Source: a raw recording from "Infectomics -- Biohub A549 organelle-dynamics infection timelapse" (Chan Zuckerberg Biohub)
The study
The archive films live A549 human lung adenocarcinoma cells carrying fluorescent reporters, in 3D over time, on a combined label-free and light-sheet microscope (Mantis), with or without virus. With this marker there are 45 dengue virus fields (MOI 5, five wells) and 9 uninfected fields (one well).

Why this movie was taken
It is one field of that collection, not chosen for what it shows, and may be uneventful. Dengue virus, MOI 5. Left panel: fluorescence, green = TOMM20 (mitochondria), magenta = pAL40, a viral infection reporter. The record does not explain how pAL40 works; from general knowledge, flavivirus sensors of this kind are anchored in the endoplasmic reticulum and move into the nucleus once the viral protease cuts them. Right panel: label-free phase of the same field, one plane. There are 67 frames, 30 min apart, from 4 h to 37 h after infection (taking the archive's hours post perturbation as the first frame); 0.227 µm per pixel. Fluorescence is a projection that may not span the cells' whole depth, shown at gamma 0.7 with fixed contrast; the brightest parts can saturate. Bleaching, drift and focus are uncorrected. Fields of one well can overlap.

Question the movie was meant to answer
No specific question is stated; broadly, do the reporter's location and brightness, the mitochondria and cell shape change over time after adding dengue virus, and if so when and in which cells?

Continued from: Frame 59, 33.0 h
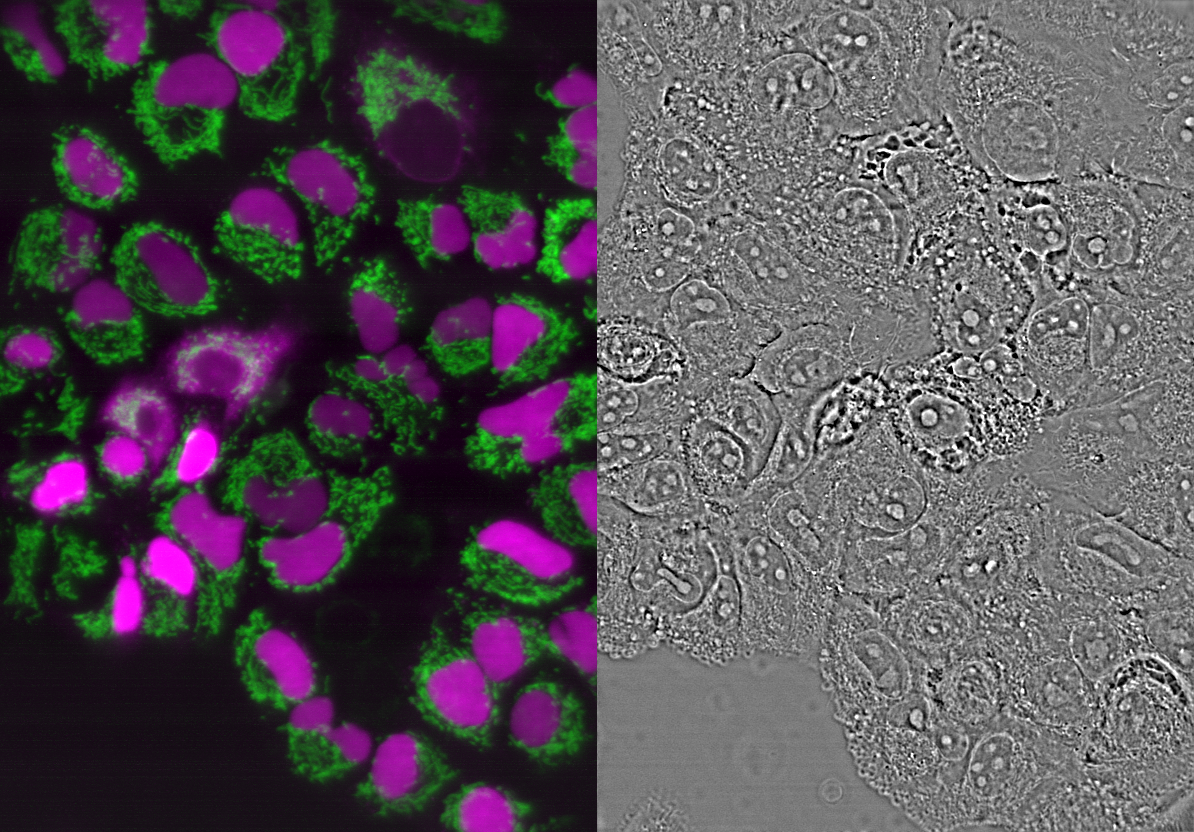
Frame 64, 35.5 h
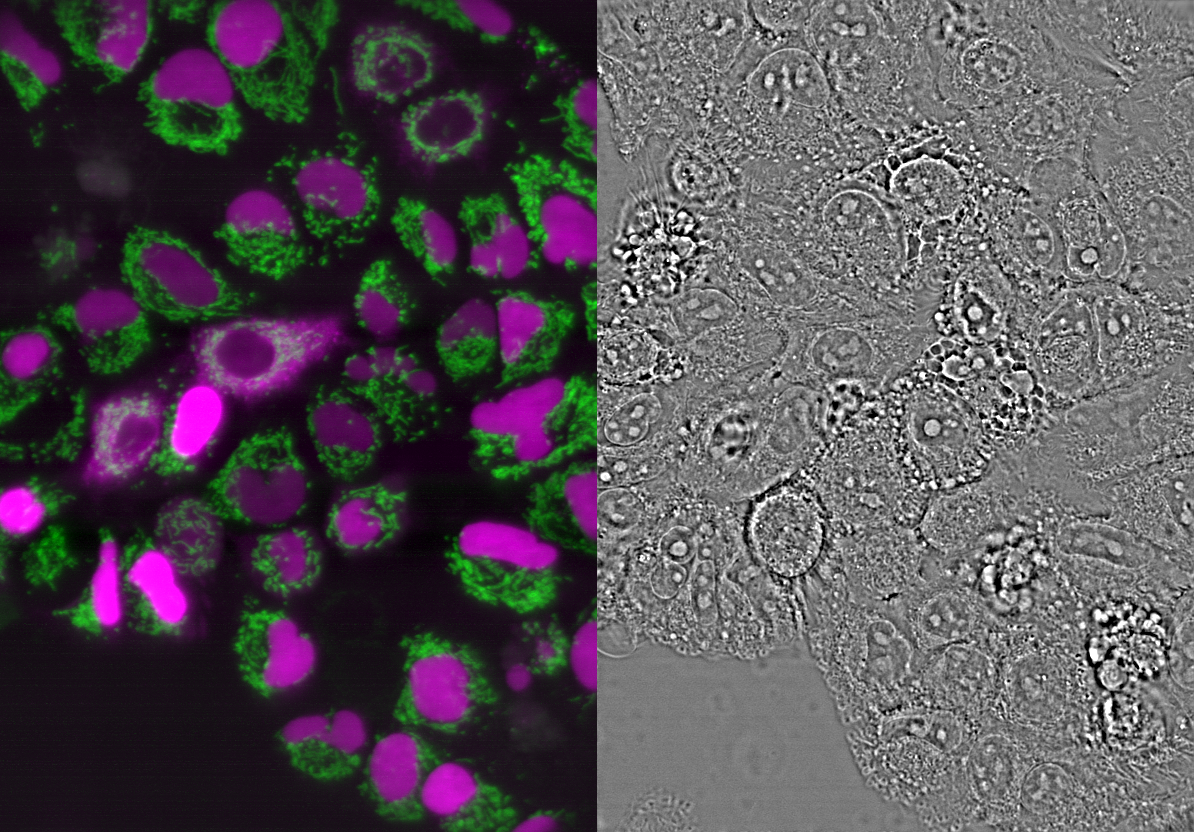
Death becomes a wave: at least five nucleus-positive cells collapse in 2.5 h. One beside the large left pair loses its filled nucleus by 33.5 h, two at upper left bleb by 34 and 35 h, and one at lower right by 34 h. Their reporters fade from rough remnants without daughters, fitting apoptosis. A second lower-right cell joins at 35.5 h, its pAL40 reduced to small fragments. Uninfected fields imaged the same way show no such wave: rough, refractile bodies cover about 1% of them now, against nearly 9% here. Imaging stress alone is therefore unlikely and late viral injury more so, although a nearly unlabelled cell, whose infection cannot be scored, also blebs.

The upper-right holdout provides another control. It rounds on retraction fibres at 34.5 h and splits by 35 h; at 35.5 h mitochondria ring both daughters' nuclei, which stay dim. By contrast, a central nucleus-positive cell disperses pAL40 at 34.5 h, shows a metaphase plate at 35 h and has two refilled nuclei by 35.5 h. Rapid filling thus depends on reporter already freed before mitosis, probably by cleavage. Its left neighbour, with a lobed nucleus, has rounded by 35.5 h.

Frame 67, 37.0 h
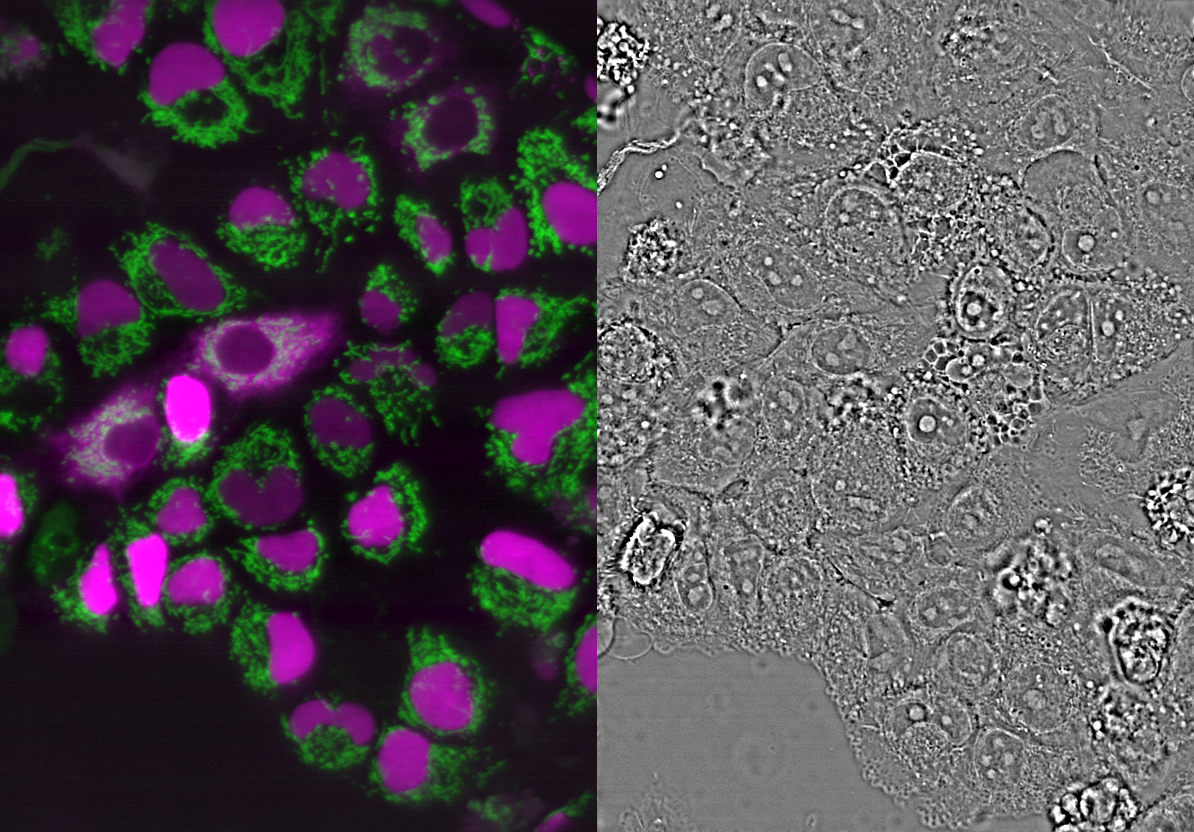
Death and division run side by side to the end. Three more nucleus-positive cells collapse: those at the upper-left and right edges lose their filled nuclei by 36.5 h, and one at the lower edge has an indented nucleus at 36 h, a smaller one at 36.5 h and only a blebbing body by 37 h. Neighbours retract at upper left, probably opening a gap. A pAL40-poor left cell also contracts by 37 h, its TOMM20 turning diffuse; whether it is dying is unresolved, but visible reporter release clearly does not predict every cell's fate.

The rounded cell with the formerly lobed nucleus divides by 36.5 h; its daughters' nuclei fill further by 37 h as mitochondria regather. The holdouts' daughters still keep less pAL40 in the nucleus than around it, 7.5 h after division in the left pair, as uninfected cells do, supporting reporter still tethered in the ER.

Vacuolated central cells survive with networked mitochondria, so mitochondrial collapse is not a general response here. The uninfected fields reach 37 h without filled nuclei and with few dying cells, which makes dengue the likely cause of reporter release and of most of this late death, though not proof for any one cell.

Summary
These A549 cells carry pAL40, which probably stays tethered in the ER until the dengue NS2B-NS3 protease cuts it, so that freed reporter enters the nucleus. At 4 h pAL40 is cytoplasmic and punctate. A few nuclei brighten from about 7.5–8.5 h without rounding, most are filled by 17.5 h, and a lower-right pair lags, one nucleus filling from about 18 h and the other from about 22 h. Division continues throughout. Filled nuclei empty when cells round and refill in daughters, often within 30 min (15–15.5 h), as expected of a soluble pool with a nuclear localisation signal. Two holdout cells keep dark nuclei, divide at 29.5 and 35 h, and give daughters that still exclude pAL40, so mitosis alone does not release it. TOMM20-marked mitochondria scatter at mitosis and regather, but mostly stay networked around interphase nuclei. One upper-edge cell probably dies at 23.5–24 h and its fragments seem to be engulfed by a neighbour. From 31.5 h, and especially 33.5–37 h, several nucleus-positive cells shrink, bleb and lose both reporters, probably by apoptosis, while neighbours survive or divide.

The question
Largely yes. pAL40's location clearly changes, cell by cell: cytoplasmic at 4 h, nuclear in some cells at 8.5–10 h, in most by 17.5 h and in nearly all pAL40-labelled cells by 27 h, except the upper-right and large left cells and their daughters (37 h). Three uninfected fields from one well keep nuclear pAL40 at about half the perinuclear level throughout, and two other infected wells fill from about 8.5–12 h, so the release follows dengue rather than time, division or imaging. The onset matches the roughly 8 h seen with a published sensor of this type (PMC9640912). Brightness is less reliable, because expression varies and rounding concentrates reporter; TOMM20 also fades in uninfected fields. Mitochondria show no general collapse or shortening distinguishable from controls; their clear changes accompany mitosis, death or occasional stress. Cell shape changes mainly with division, then with blebbing death. By 37 h rough, dying bodies cover about 9% of this field and 5% of two other infected ones, against 0.5–2% of uninfected fields, so most late death is probably due to infection, though no single death is proven viral.

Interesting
1. Daughters keep their mother's reporter state: positive cells refill quickly, while the left holdout's daughters still exclude pAL40 7.5 h after division, as uninfected cells do. Holdouts may be uninfected, resistant or carrying poorly cleavable reporter. The pattern is fairly certain, the cause is not. Test with lineage tracking, dengue RNA or NS3 staining and a protease-dead reporter.

2. Nuclei become lobed around mitochondria-rich areas with a hollow core, often after division (15.5–20.5 h), yet some deform without dividing and one rounds up again by 24 h. Cytoskeletal forces near the centrosome are likely; softened lamina, missegregation or replication membranes gathering beside the nucleus, as described for Zika (PMC10754076), may add to this. Viral involvement is uncertain. Test by comparing nuclear shape in uninfected cells, imaging lamin, tubulin and ER, and disrupting microtubules.

3. One central cell gathers granules from 16 h and others from about 25 h, and honeycomb-like vacuoles appear by 37 h, yet these cells survive with networked mitochondria while others die. Fine granules also ring some uninfected cells, whereas coarse vacuoles were noticed only in infected fields. This could be lipid storage, or ER or endosomal swelling. The structures are clear, their identity unknown. Test with lipid, ER and lysosome markers, plus caspase reporters in infected and uninfected cells.

